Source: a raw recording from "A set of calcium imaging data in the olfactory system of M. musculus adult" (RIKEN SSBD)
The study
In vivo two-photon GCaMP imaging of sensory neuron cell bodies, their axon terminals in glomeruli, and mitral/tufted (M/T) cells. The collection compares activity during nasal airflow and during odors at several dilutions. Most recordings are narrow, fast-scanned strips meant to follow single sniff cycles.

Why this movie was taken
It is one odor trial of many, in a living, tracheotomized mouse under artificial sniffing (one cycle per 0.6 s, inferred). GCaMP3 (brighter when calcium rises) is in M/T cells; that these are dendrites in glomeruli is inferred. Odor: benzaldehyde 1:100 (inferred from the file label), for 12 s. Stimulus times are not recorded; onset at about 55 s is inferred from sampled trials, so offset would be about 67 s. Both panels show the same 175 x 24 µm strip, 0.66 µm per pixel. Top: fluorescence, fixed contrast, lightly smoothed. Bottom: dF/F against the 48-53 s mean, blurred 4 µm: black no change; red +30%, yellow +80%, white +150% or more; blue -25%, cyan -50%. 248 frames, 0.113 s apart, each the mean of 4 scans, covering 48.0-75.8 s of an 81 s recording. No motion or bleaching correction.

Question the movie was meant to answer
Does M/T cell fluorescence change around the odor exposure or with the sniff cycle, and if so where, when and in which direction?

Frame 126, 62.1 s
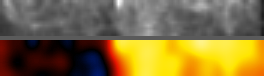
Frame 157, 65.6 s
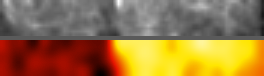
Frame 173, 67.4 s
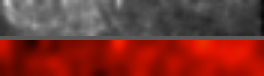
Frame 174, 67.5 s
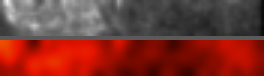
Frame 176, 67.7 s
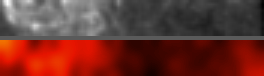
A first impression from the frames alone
The neighbour's excitation is a slow ramp that starts before odor offset and continues through it, then outlasts the odor by almost 9 s. Seen: the neighbour's average moves from about -10% (58.6 s) through baseline (about 62 s) to 10-20% (65.6 s), nearly 30% at its last odor-phase crest, 42% at 68.2 s and 50-55% by 70.5-72.3 s. It still crests near 42-44% at 75.8 s. Apart from the timing change near 67.3-67.6 s, the climb looks like one process lasting about 12 s, not a response created at offset. Inference: a slow variable started by odor onset may be building, such as fading inhibition plus rising gain, slow neuromodulation, or late odor build-up in the mucus reaching a receptor with slow washout. Calling it an offset or rebound response may therefore be wrong. The background does not predict a tuft that is most active after the odor has gone.

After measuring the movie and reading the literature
Neighbour's rise jumps when the odor ends
In four of four repeats in one mouse, a patch of smell-circuit dendrites beside a strongly odor-driven one dims and partly recovers during a 12-second odor, then brightens when the odor ends; the jump is abrupt in three repeats and less distinct in this movie, which has the largest early rise.

What could not be tested comes first. No movie with another odor duration, no blank trial and no sensory-terminal recording was available, and in this file alone curve shape does not separate one climb from two: a single sigmoid fits as well as a ramp plus an offset step.

The left tuft does behave broadly as described. It dims to -13% at 57.5 s, is above baseline for good from 61 s, reaches about +30% at 65-67 s, peaks near +76% at about 71 s and stays high to the end of the clip.

The case against a single climb comes mainly from repetition. In three of three other trials of the same field the tuft also dims and partly recovers, but only 22-31% of the rise comes before 67.0 s. A steep step then begins within 0.1 s of the same moment, as the driven neighbour's signal collapses. Across the tuft the offset rise is the steepest in 36 of 36 tiles in those trials and 9 of 12 in this one. File 24 is the odd one, with 58% of the rise beforehand. Its ramp map and its post-odor increment map resemble each other little, 0.13, or 0.22 after allowing for movement, although each is highly reproducible.

The sniff rhythm fits this but proves less than it seems. During odor the tuft's pulsing is weak and shifted, and after odor it is back near its clean-air phase in 48 of 48 tiles. The shifted in-odor pulsing could be scattered light from the driven neighbour. Removing the largest possible scatter leaves the conclusion standing: the offset step becomes larger, at 0.37-0.57 per second. The apparent doubling of sniff amplitude shrinks to 1.05-1.3 fold relative to the raised mean.

The best account is suppression with slow partial recovery and a variable in-odor rise, followed by an OFF excitation timed by the end of the odor. What is seen is timing; whether inhibition is released, the cells rebound or sensory input recovers is untested. Frames average four scans over 0.113 s, too little to make or hide the slow trend. No motion correction was applied; small shifts, focus change and a source beyond the left edge may inflate the ramp in file 24.

The kind is known. OFF cells shown by varying odor duration to follow offset are in PMC3578271, mitral OFF and slowly rising responses in PMC4219419. What remains is one tuft, in one mouse, with one odor, over four trials, that stays raised for at least 8 s. The source paper was not found or read.

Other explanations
1. One slow ramp timed from onset (the reader's reading): 0.1 for this trial, under 0.05 for the set. For: equal single-sigmoid fit here. Against: step in 3 of 3 replicates, steeper after scatter removal here, map mismatch.

2. In-odor ramp of trial 24 as fading inhibition or slow recruitment of a weakly tuned tuft: about 0.45 for that component. For: in-odor sniff amplitude grows from about 0.02 to 0.08 while the neighbour's does not. Against: not of this size in 3 of 3 other trials.

3. Scattered or out-of-focus light from the driven tuft. For: in-odor sniff phase lies near it, and a scatter fraction of 0.05-0.13 would remove most of the in-odor sniff signal. Against: that fraction predicts an onset jump of +0.13 to +0.33, whereas -0.09 to +0.02 was seen (unless suppression masks it), and scatter falls while the tuft rises. Likely contributor to in-odor phase; about 0.05 as cause of the ramp, under 0.02 for the step.

4. Another source beyond the left edge: columns x 0-10 jump at odor onset and reach about +65% before offset in trial 24 (a check plot). About 0.2 as main cause of the ramp; the interior rises too.

5. Movement or focus: 0.3-0.5 um shift late in odor in trials 24 and 25, fine contrast changing with time in 4 of 4. About 0.15 for the ramp; about 0.05 for the step, which recurs with the same timing in four trials.

6. Late odor build-up with slow washout: about 0.05. The rise comes as odor leaves and the later phase is the clean-air phase.

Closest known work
Nearest: PMC3578271 (opened at matching passages). Juxtaglomerular neurons with OFF calcium responses; longer odor delayed the response equally, so it followed offset and was not a late ON response. Same: offset-timed excitation, and the control that cannot be run here. Differs: juxtaglomerular cells, synthetic dyes, short pulses, transient responses. Left as new: a whole M/T tuft that dims in odor and stays raised for at least 8 s afterwards.

PMC4219419 (opened at passages): mitral cells sometimes show OFF responses and some keep rising in long odor; none in almost 1000 external tufted cell-odor pairs. Both components known; cell bodies, not one tuft with both.

PMC8059884 (opened at passages): slow facilitating, suppressive and slowly decaying glutamate signals on M/T dendrites; suppression mostly mirrored in input. Supports an input-level origin; no offset step in the passages read.

PMC6397952 (opened at passages): M/T units selective for concentration decrements, independent of step duration; spikes, single sniffs.

PMC8127944 (opened) cites rebound in tufted cells after inhibition. PMC11908152 (opened): suppression in M/T glomeruli rises with excitation of others. PMC6597857 (opened): inhalation-linked suppression. PMC8275716 (opened): no match for offset or rebound. PMC7335155 (abstract only): antagonism in sensory neurons.

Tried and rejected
Kept but weakened: the dip at 67.1 s (not clearly above later falls, could be loss of scatter); the sniff-phase switch (in-odor phase may be scatter); the doubled sniff amplitude (nearly vanishes after division by the mean). An early map correlation shared frames with opposite sign and was biased; redone with disjoint frames and with motion gradients removed. A steady trend over repeats: pre-offset fractions 0.22, 0.31, 0.58, 0.25 for trials 21, 22, 24, 25, so no. Scatter as cause of the rise: rejected, subtraction sharpens the step. Repeated frames and saturation: none of note.

